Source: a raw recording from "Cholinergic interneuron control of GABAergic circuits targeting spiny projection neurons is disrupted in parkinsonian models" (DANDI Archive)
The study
Cholinergic interneurons release acetylcholine in the striatum, where it acts on GABAergic interneurons that regulate spiny projection neurons. The authors compare this circuit in control mice and mouse models of Parkinson's disease.

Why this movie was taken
It is one of many repeated trials imaging electrically evoked acetylcholine release in 280 µm sagittal brain slices. This is a control male C57BL/6 mouse (mouse 3 of its group, slice 2, field 1, trial 3). Two-photon imaging (920 nm) shows GRAB-ACh3.0, a membrane sensor that brightens when it binds extracellular acetylcholine. Left: fluorescence, fixed linear contrast. Right: dF/F against the 3 s before the pulse, -20% (black) to +150% (white), more heavily smoothed, dim pixels damped. The field is a disc 50 µm across; black corners and central dot are unscanned; fine flicker is photon noise. The clip runs 0 to 9.145 s (179 frames, about 51 ms apart). One electrical pulse is logged at 4.95 s, from a bipolar electrode outside the field. Frames are smoothed 1-2-1 over three, blurring onset timing; motion and bleaching are uncorrected. The caption names no drug; the treatment table is not supplied. Structures are unlabelled.

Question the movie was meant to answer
Does sensor fluorescence change around a single pulse in control striatum, and if so when, where and for how long?

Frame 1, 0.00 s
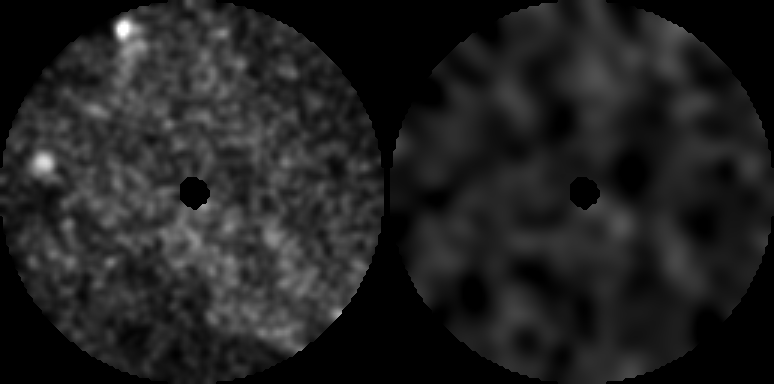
This patch of striatal neuropil is at rest, about five seconds before the stimulus. Cholinergic interneurons are only about 1% of striatal neurons (PMC9142149), but their dense axons supply most of the striatum's acetylcholine. In slices they often fire spontaneously, and acetylcholinesterase clears each release quickly. Released acetylcholine acts on muscarinic receptors and on nicotinic receptors, including those on GABAergic interneurons that inhibit spiny projection neurons.

GRAB-ACh3.0, built on a muscarinic receptor scaffold, sits in the membranes of expressing cells and reports acetylcholine reaching their surface. The pulse should excite cholinergic axons directly, and possibly other fibres that recruit them, so the test is how far and how long acetylcholine rises here.

For now, sensor-bearing membrane gives a diffuse, mottled glow, as expected of intermingled fine dendrites and axons. Dimmer patches are probably somata, fibre bundles or weakly expressing tissue. Two compact bright spots could be strongly labelled processes or autofluorescent material; brightness alone does not mark them as release sites. dF/F stays near baseline, with scattered weak patches that photon noise can explain, so no organised release is evident. Because dF/F is relative, tonic acetylcholine could be present and already included in the baseline.

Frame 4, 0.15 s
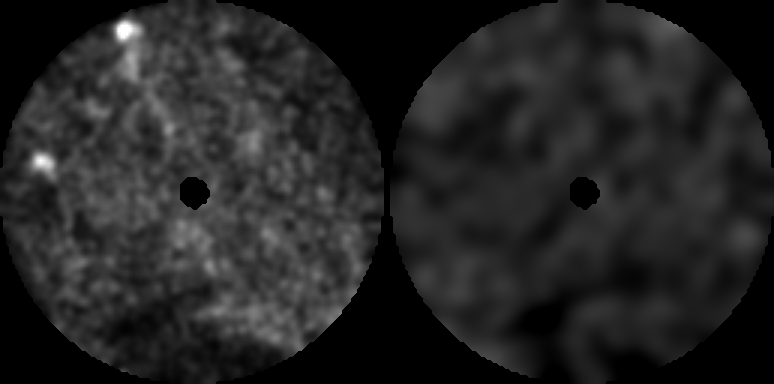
The striatal patch stays at rest, with no coordinated acetylcholine release in these 150 ms. The weak dF/F patches of the first frame fade and others appear elsewhere. A release event large enough to stand out should instead leave a patch that holds its place for several frames, because GRAB-ACh3.0 typically takes hundreds of milliseconds or more to dim after binding. Spontaneous firing of cholinergic interneurons could still be releasing small amounts below the noise, or holding a steady tone that the baseline absorbs.

A thin, faint process now shows more clearly, running from the upper bright spot into the neuropil. This makes a labelled neurite somewhat more likely for that spot than isolated autofluorescent debris, though its cell type is unknown. Near the lower dim region, a dark and a faintly bright dF/F patch lie side by side along a tissue boundary, so slight tissue movement could explain them as well as any change in acetylcholine.

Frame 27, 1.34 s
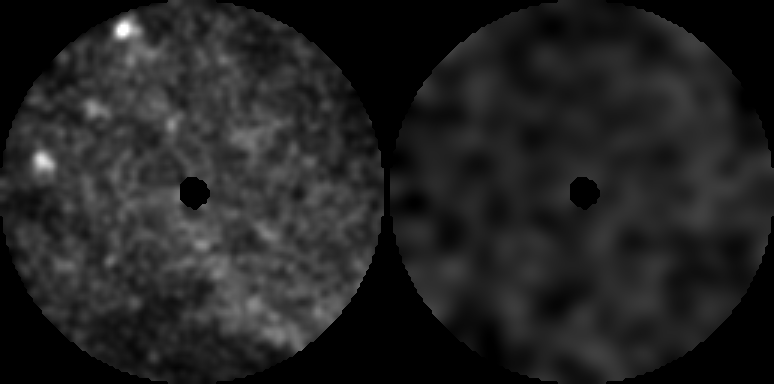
The striatal patch stays at rest over this further 1.2 s, with no resolvable acetylcholine release. dF/F patches change place between samples about 0.2 s apart, and none persists or spreads as sensor-bound acetylcholine would. The baseline is taken from about 1.95 to 4.95 s, so this earlier period is being compared with tissue recorded later. The whole interior starts slightly above that later level, about 4-5% through the first half second, and eases to about 2-3% by 1.2 s. Other control recordings from this study begin 5-9% high and sink in the same way, so early bleaching or sensor settling at the start of illumination explains it better than a fall in acetylcholine tone.

Cholinergic interneurons may still be firing, with cholinesterase keeping each release too brief or local to detect here. The paired patches at the lower boundary did not last, so noise in dim, weakly labelled tissue now seems likelier than lasting displacement. The two bright spots hold their places, and a fainter spot between them recurs, probably another labelled process. The thin process below the upper spot shows only in fragments, so its continuity remains uncertain.

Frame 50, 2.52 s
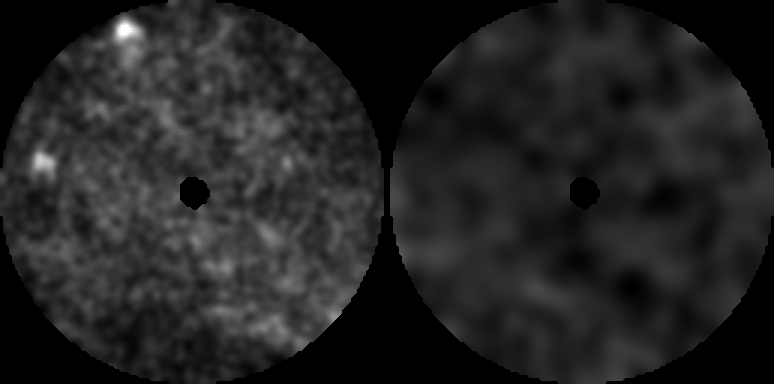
The striatal patch remains at rest, still about 2.4 s before the pulse, and shows no resolvable acetylcholine release. Weak dF/F patches, including those near the dim lower region, change place between samples about 0.2 s apart. A synchronous volley from many cholinergic axons should instead brighten much of the neuropil together and fade more slowly. Scattered, unsynchronised release from spontaneously firing interneurons remains possible below the noise.

From about 1.95 s the tissue is inside its own baseline window, so a mean dF/F near zero is now partly built in and says less about steady acetylcholine tone. A brief, large release would still stand out, and none does.

A short extension beneath the upper bright spot recurs in most samples, which strengthens the case for a labelled process there, although its longer course into the neuropil remains unresolved. Its steady position also argues against large tissue movement.

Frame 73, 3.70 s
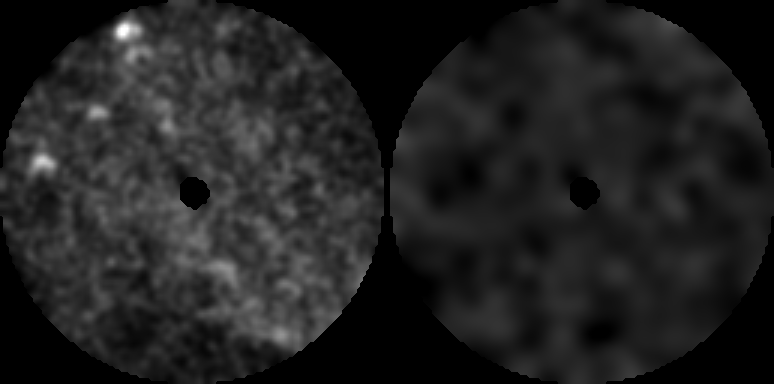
The striatal patch stays at rest, with about 1.25 s left before the pulse and still no resolvable acetylcholine release. The strongest local dF/F rise, near the lower dim region at about 2.7 s, is gone by the next sample 0.2 s later. Acetylcholine bound to the sensor should fade more gradually, so photon noise in weakly labelled tissue explains it better. Any ongoing interneuron firing therefore remains below detection, and this quiet stretch sets the noise level that an evoked response must exceed.

A short labelled segment between the upper bright spot and the centre recurs in most samples, roughly in line with the extension below that spot. This modestly strengthens the case for one longer neurite, though the gaps leave it unproven. The fainter spot between the two bright ones stands out more at 3.70 s, but without a matching lasting dF/F rise, so it is probably a stable labelled structure flickering with noise rather than a release site.

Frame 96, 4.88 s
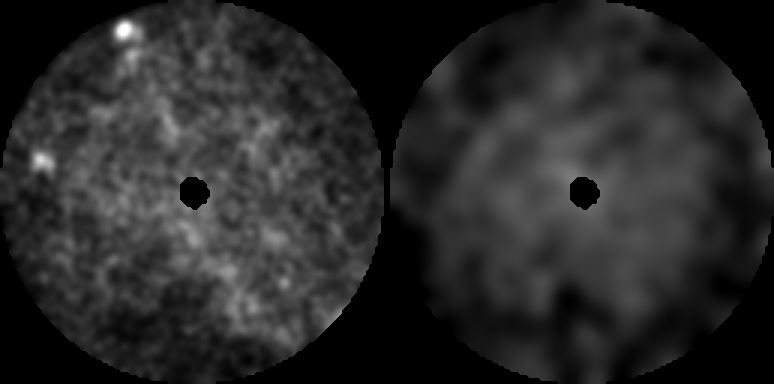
Acetylcholine is probably beginning to rise across much of this striatal patch. The neuropil stays at rest through 4.83 s, then in the single frame at 4.88 s GRAB-ACh3.0 dF/F lifts together over most of the inner field, to about 25% on average and somewhat more near the centre, well above the earlier flicker. Many cholinergic axons releasing almost together would give such a broad, diffuse rise, whereas a lone release site should start as a spot.

The label precedes the pulse by about 70 ms, but frame smoothing mixes in the next frame, which probably spans the pulse. Evoked release is therefore likelier than a spontaneous volley, though a real early start is not excluded. The rim stays near baseline. If the scan spirals inward, the rim was simply sampled before the pulse, so this is not yet evidence of acetylcholine spreading outward from the centre. The dim lower region also changes little, but most of it lies toward the rim and its weak signal is damped. The two bright spots do not visibly brighten with the neuropil, so nothing yet marks them as release sites.

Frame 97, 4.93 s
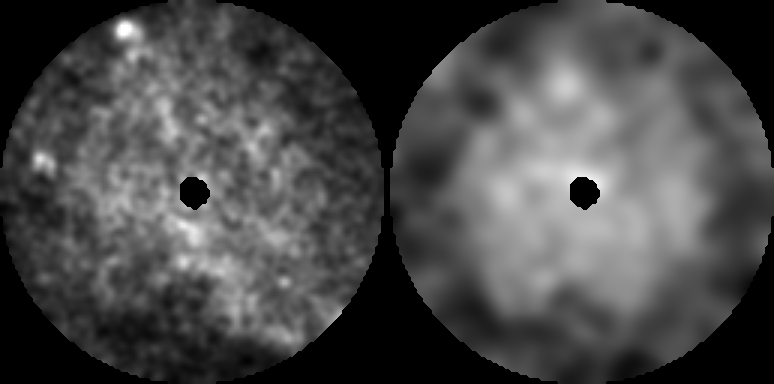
Acetylcholine is now rising steeply through the striatal neuropil. Within one frame, GRAB-ACh3.0 dF/F over the inner field climbs from about 25-30% to roughly 80-90%, and the raw neuropil brightens with it. The pulse probably fired many cholinergic axons nearly together, releasing acetylcholine faster than cholinesterase could clear it. Whether those axons were excited directly or through other fibres cannot be told here.

The two steps fit one abrupt rise beginning in this frame, with temporal smoothing carrying a fraction back to 4.88 s, so a spontaneous early start now looks less likely. The rim has begun to lift, to perhaps 30%. Its border with the brighter interior is roughly concentric with the scan, favouring later sampling of the interior over outward diffusion; if so, the rim should catch up in the next frame.

Brighter patches within the interior, including beside the unscanned centre, may be noise or uneven release. The two bright spots still show no clear rise.

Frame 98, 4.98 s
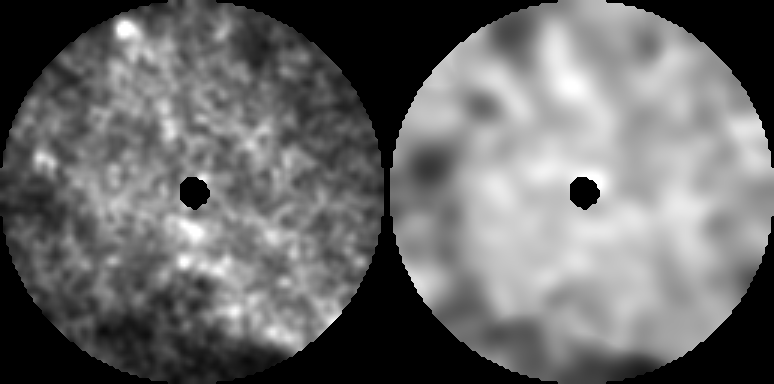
Acetylcholine is now raised across almost the whole striatal patch. GRAB-ACh3.0 dF/F reaches about 112% in the interior, while the rim jumps from about 24% to 77% on average. This catch-up supports later sampling of the interior over outward diffusion. The interior's three steps, near 25, 83 and 112%, are what frame smoothing would make of one abrupt rise, so most release and sensor binding probably took about one frame. A slightly higher brief peak that is already turning down would give the same three values. A synchronous axonal volley explains this well; whether acetylcholine release is already over cannot be seen, because sensor unbinding lags behind free acetylcholine.

Both bright spots coincide with dark dF/F patches, rising only about 20-30% while the tissue around them rises 70-85%. Their extra glow therefore does not scale with acetylcholine. This weakens the earlier labelled-neurite reading: autofluorescent material or sensor trapped inside cells, out of reach of acetylcholine, now seems likelier. The short segment between the upper spot and the centre, by contrast, brightens as fully as the neuropil, so it carries sensor on exposed membrane. The dim lower region lags with the rim and is damped, so it cannot be called release-poor. Brighter streaks in the upper neuropil may be uneven release or noise.

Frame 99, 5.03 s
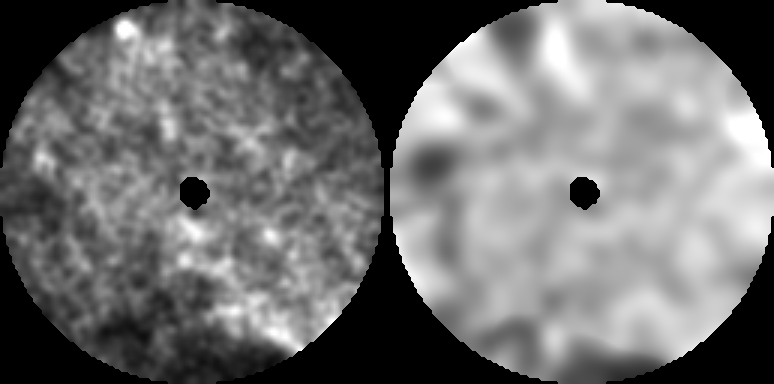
Acetylcholine signalling in the interior has just passed its peak, while the rim is reaching its own. Interior GRAB-ACh3.0 dF/F falls from about 112% to 98%, and the rim climbs from about 77% to 97% on average. The rim is repeating the interior's steps about one frame late, as expected if it was scanned just before the pulse, so this offset is still not evidence of outward spread. Only scattered rim patches reach 120-140%, mostly in dimmer tissue where noise is inflated. On average the rim peaks no higher than the interior did, so more release there is not shown.

The interior's turn suggests that the synchronous release has largely ended and that cholinesterase is beginning to outpace any remaining supply. Sensor unbinding adds a lag, so free acetylcholine may already have dropped further than the fluorescence shows.

Both bright spots still sit in weakly responding patches, supporting autofluorescence or sensor hidden from acetylcholine, although adjacent smoothed frames share data. The dim lower region has now risen too, to about 70% even with damping, so acetylcholine reaches its weakly labelled membranes as well.

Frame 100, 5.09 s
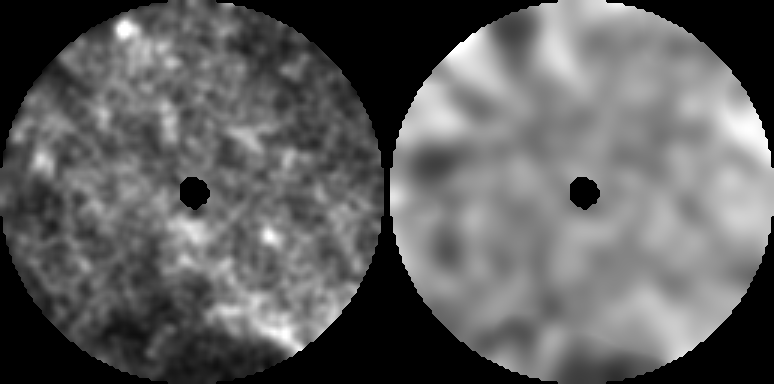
Acetylcholine signalling has passed its peak and is falling across the striatal neuropil. GRAB-ACh3.0 dF/F over the interior drops from about 98% to 75% in one frame, well beyond the flicker, and the raw neuropil dims with it. Cholinesterase is probably now removing acetylcholine faster than axons supply it, so the synchronous release has largely ended. Defocus could also dim the neuropil, but the bright spots stay sharp and in place.

Losing nearly a quarter of the signal in about 50 ms means the sensor is following clearance fairly closely, although still with some lag.

The decline is broad rather than retreating toward particular sites, as expected if cholinesterase acts throughout the neuropil. The rim turns down as well, from about 97% to 82%, and stays only slightly above the interior, as it should if it was sampled a little earlier relative to the pulse. A few brighter rim patches remain above 100%. Both bright spots still lie in weakly responding patches.

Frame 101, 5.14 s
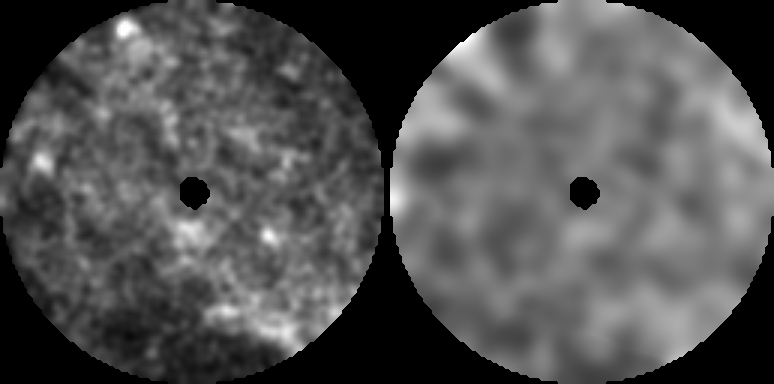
Acetylcholine signalling keeps falling throughout the striatal neuropil. Interior GRAB-ACh3.0 dF/F drops from about 75% to 59%, and the raw neuropil dims again. The last two steps, near 22 and then 17 percentage points, each remove between a fifth and a quarter of the remaining signal. A roughly exponential decay with a time constant near 0.2 s would look like this, although two smoothed steps are too few to fix its shape.

Cholinesterase breaking down acetylcholine with little new release probably explains the fall. In other striatal slices, a drug that inhibits cholinesterase prolongs the GRAB-ACh3.0 signal after a single pulse (PMC13449880). Sensor unbinding sets a lag, so free acetylcholine has probably dropped further than the sensor shows.

The rim is declining in step, from about 82% to 65%. A few edge patches stay high, but they lie in dim tissue where noise is inflated, so they are weak evidence of prolonged release. Both bright spots still respond weakly and stand out more as the neuropil around them dims.

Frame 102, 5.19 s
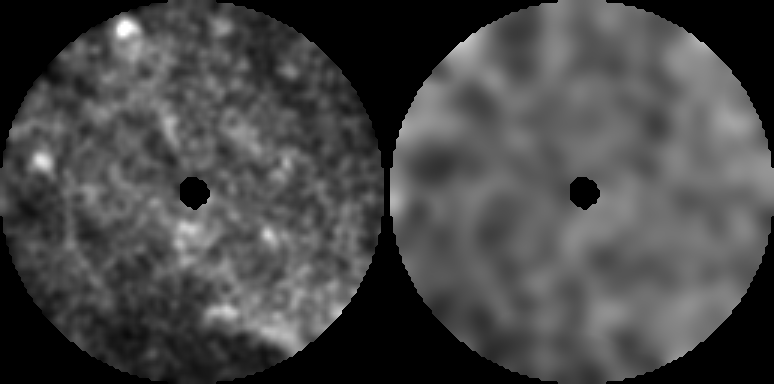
Acetylcholine signalling continues to fade across the whole patch, but more slowly in absolute terms. Interior GRAB-ACh3.0 dF/F eases from about 59% to 48%, a step of some 11 points after steps near 22 and 17. Each step removes a fairly constant share, around a fifth, which strengthens the case for a roughly exponential decay with a time constant near 0.2 s. Continuing cholinesterase action and sensor unbinding, with no second burst of release, would explain this.

The brightest edge patches are fading too, and the rim average, near 49%, now matches the interior, so sustained release at the rim looks unlikely.

In other striatal work, cholinergic interneurons often pause after synchronous excitation (PMC12187130). A pause here could hold new release low, and a later dip below baseline would be a hint of it; the signal is still well above baseline.

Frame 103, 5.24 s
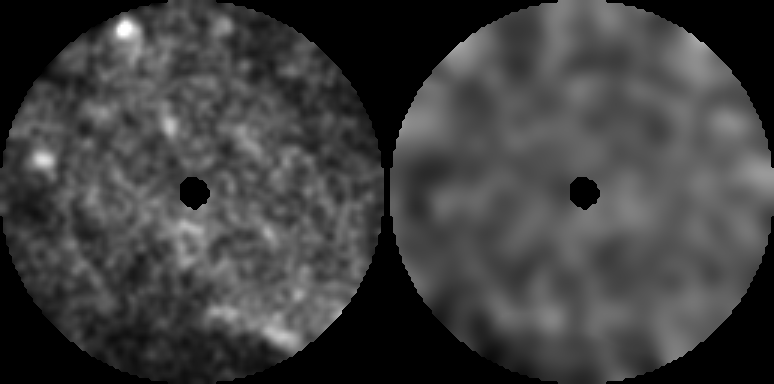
Acetylcholine signalling keeps fading across the striatal patch, now about 0.3 s after the pulse. Interior GRAB-ACh3.0 dF/F falls from about 45-50% to roughly 35-40%, again losing around a fifth of what remained. The steps keep shrinking in proportion to the signal, which still fits a decay with a time constant near 0.2 s and gives no sign of a second release. Cholinesterase is probably still keeping free acetylcholine low while the sensor unbinds, but fluorescence alone cannot separate clearance from unbinding.

The patch at the rim next to the lower bright spot drops from about 90% to nearly the interior level within one frame. That is much faster than its surroundings, so noise in dim tissue probably inflated it, and it is not evidence of a lasting release site. The tissue around the lower bright spot stays near 5-10%, further support for fluorescence there that acetylcholine does not reach. The interior remains above baseline, so an interneuron pause cannot yet be judged.

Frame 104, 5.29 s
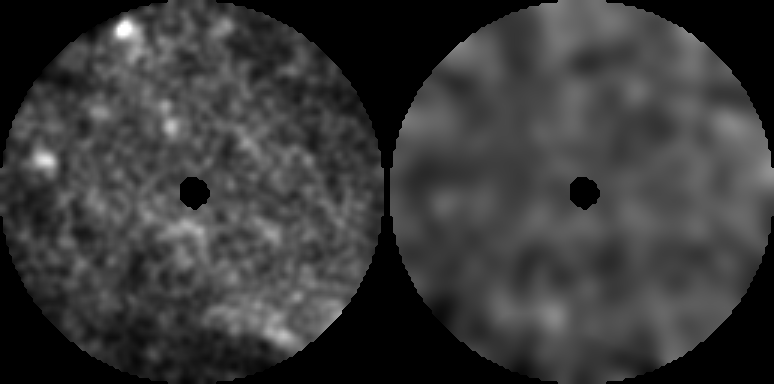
Acetylcholine signalling is still winding down across the striatal patch, about 0.35 s after the pulse. Interior GRAB-ACh3.0 dF/F eases from about 39% to 30%, as expected from the 98% seen at 5.03 s if the time constant is near 0.2 s. The decay therefore still fits a single exponential, with no sign of renewed release, although a small slow component would not yet show. Cholinesterase action and sensor unbinding probably continue together.

The rim average now equals the interior, near 31%, leaving only a few brighter patches. Some of these hold their place near 70-80%, but they lie in dimmer tissue and neighbouring smoothed frames share data, so local slow clearance or lingering release is not established. The interior is still above baseline, so whether cholinergic interneurons are pausing remains open.

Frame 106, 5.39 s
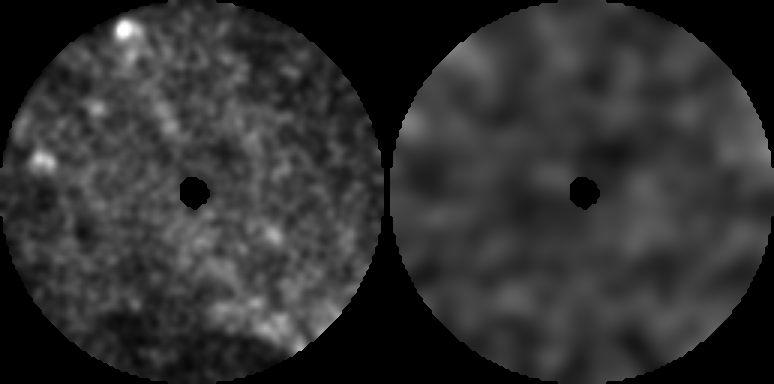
Acetylcholine signalling is approaching its resting level across the patch, about 0.45 s after the pulse. Interior GRAB-ACh3.0 dF/F falls from about 30% through 23% to 18%, as predicted from the 98% at 5.03 s with a time constant of about 0.22 s. One decay therefore still describes the fall, with no slow tail or second release yet apparent. Cholinesterase has probably cleared most of the evoked acetylcholine, leaving the last bound sensor to unbind.

The rim patch that held near 70-80% drops to roughly 35-40%, so lingering release or slow clearance there now looks unlikely.

A dark patch beside the unscanned centre reaches about baseline, but it is no larger than the earlier flicker and does not show a local interneuron pause. The labelled segment between the upper bright spot and the centre is visible again, supporting a stable neurite, although its link to that spot remains unproven.

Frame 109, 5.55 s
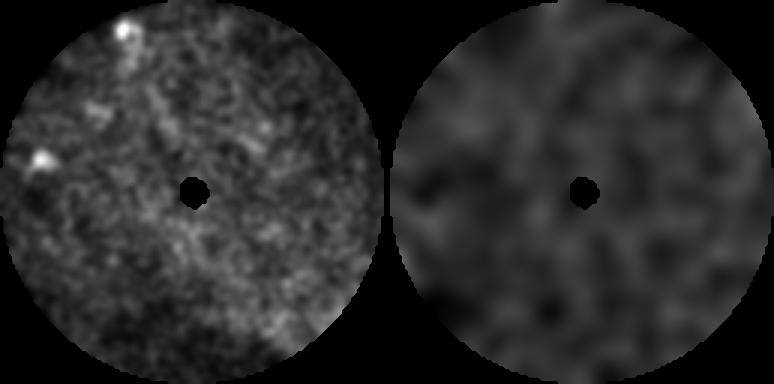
Acetylcholine signalling is nearing rest about 0.6 s after the pulse, but its fall is slowing. Interior GRAB-ACh3.0 dF/F slips from about 18% to 13%, while the decay followed until 5.39 s would have reached about 9%. The last two steps remove only 7-10% of the remaining signal each, instead of about a fifth. The gap is small, but it is broad and beginning to exceed what averaging over so much tissue leaves as noise, so a slow component may be emerging. Slower final clearance, a little continuing release or a small drift could each cause it.

The rim has joined the interior, near 11%: its last brighter patches fade by about 5.55 s, so no lasting release is evident at particular sites there.

A small spot at the edge of the dim lower region falls below baseline from about 5.45 to 5.55 s. One noisy scan spread by frame smoothing would do this, and an interneuron pause should lower acetylcholine more widely. The dark patch beside the centre has gone, confirming it as flicker. Most neuropil remains above baseline, so a pause is still untested.

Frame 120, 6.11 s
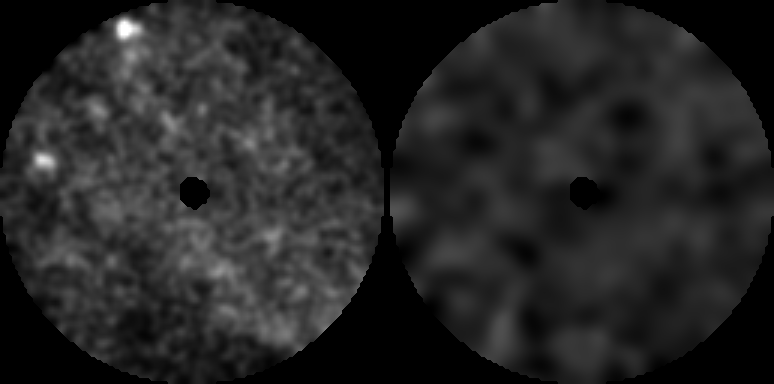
Acetylcholine signalling does not go straight back to rest. Interior GRAB-ACh3.0 dF/F falls to about 8% by 5.65 s, then holds near 8-9% until about 6.06 s, when the earlier 0.2 s decay would have left about 1%. Only then does it drop, to about 5% at 6.11 s, 1.1 s after the pulse. The plateau covers the interior and rim alike and is somewhat weaker only in the quarter holding most of the dim tissue, so it is a field-wide shoulder rather than flicker.

Its flatness fits a trickle of further release balancing cholinesterase, perhaps from interneurons or fibres still active after the pulse, better than simple unbinding, which should keep declining. A small focus or illumination change is not excluded, but the tissue does not shift, and the lower bright spot brightens by only about 3%, within its noise. Another control field from this slice shows no such shoulder and is at baseline by about 5.8 s, so it may be specific to this trial or field.

The interior average never falls below baseline here. Dark patches beside the centre and near the dim lower region come and go between samples, unlike the broad dip of an interneuron pause, but the shoulder could hide a small one. The labelled segment between the upper bright spot and the centre outlasts the response, supporting a stable neurite.

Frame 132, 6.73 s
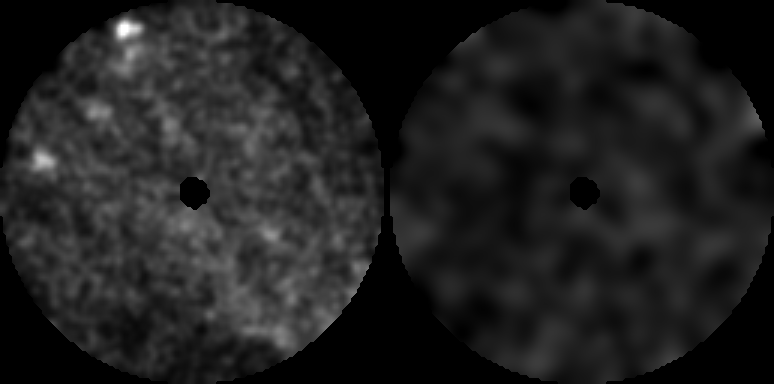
Acetylcholine signalling now completes its return to rest. Interior GRAB-ACh3.0 dF/F, about 5% at 6.11 s, falls to about 1% by 6.3 s and stays close to zero to 6.73 s, nearly 1.8 s after the pulse. The small shoulder after the main transient has therefore ended, whether because residual release stopped and cholinesterase cleared it or because a brief drift reversed. No rebound release follows.

A small spot below the lower bright spot reaches about 40% at 6.52 s, above faint patches nearby at 6.32-6.42 s, but is under 10% by 6.63 s. With the 0.2 s decay measured earlier, about 60% of a real release signal should remain after 0.1 s. The tissue there is also less than half as bright as the interior, which inflates noise, so noise is likelier, though a tiny spontaneous release is not excluded.

No broad dip below baseline appears. Any interneuron pause either left resting acetylcholine little changed or altered it too slightly for this sensor to resolve.

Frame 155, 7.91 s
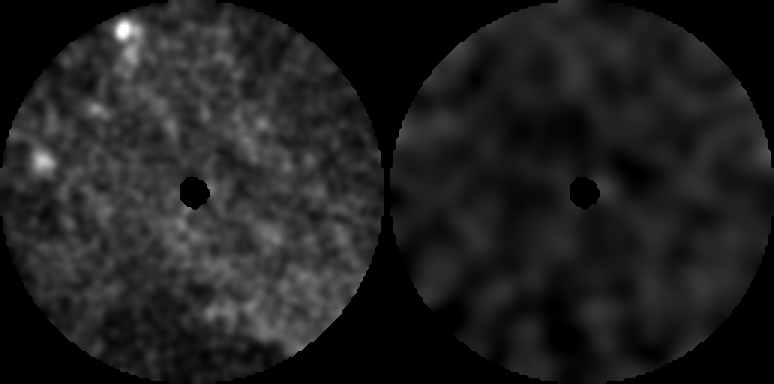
Acetylcholine signalling remains at rest across the striatal patch, now almost 3 s after the pulse. Interior GRAB-ACh3.0 dF/F stays near zero, with neither a broad second rise nor a broad dip. Cholinesterase has therefore probably kept any spontaneous release below detection, and the single pulse has left no lasting change in tone that this sensor can resolve, although slow bleaching could mask a small one.

A broad patch in the dim lower tissue brightens at 7.14 s but is gone by 7.30 s, and weaker ones appear nearby at 7.50 s. Noise in weakly labelled tissue is likelier than repeated release. Small dips beside the centre from 7.50 to 7.91 s shift position, so they do not suggest an interneuron pause.

At 7.91 s the labelled segment and the extension below the upper bright spot nearly line up, modestly favouring one neurite. The segment brightened as fully as the neuropil after the pulse, however, whereas the spot did not, so sensor hidden throughout one neurite would not explain both. The spot may hold internal sensor locally, or be separate material lying beside the neurite.

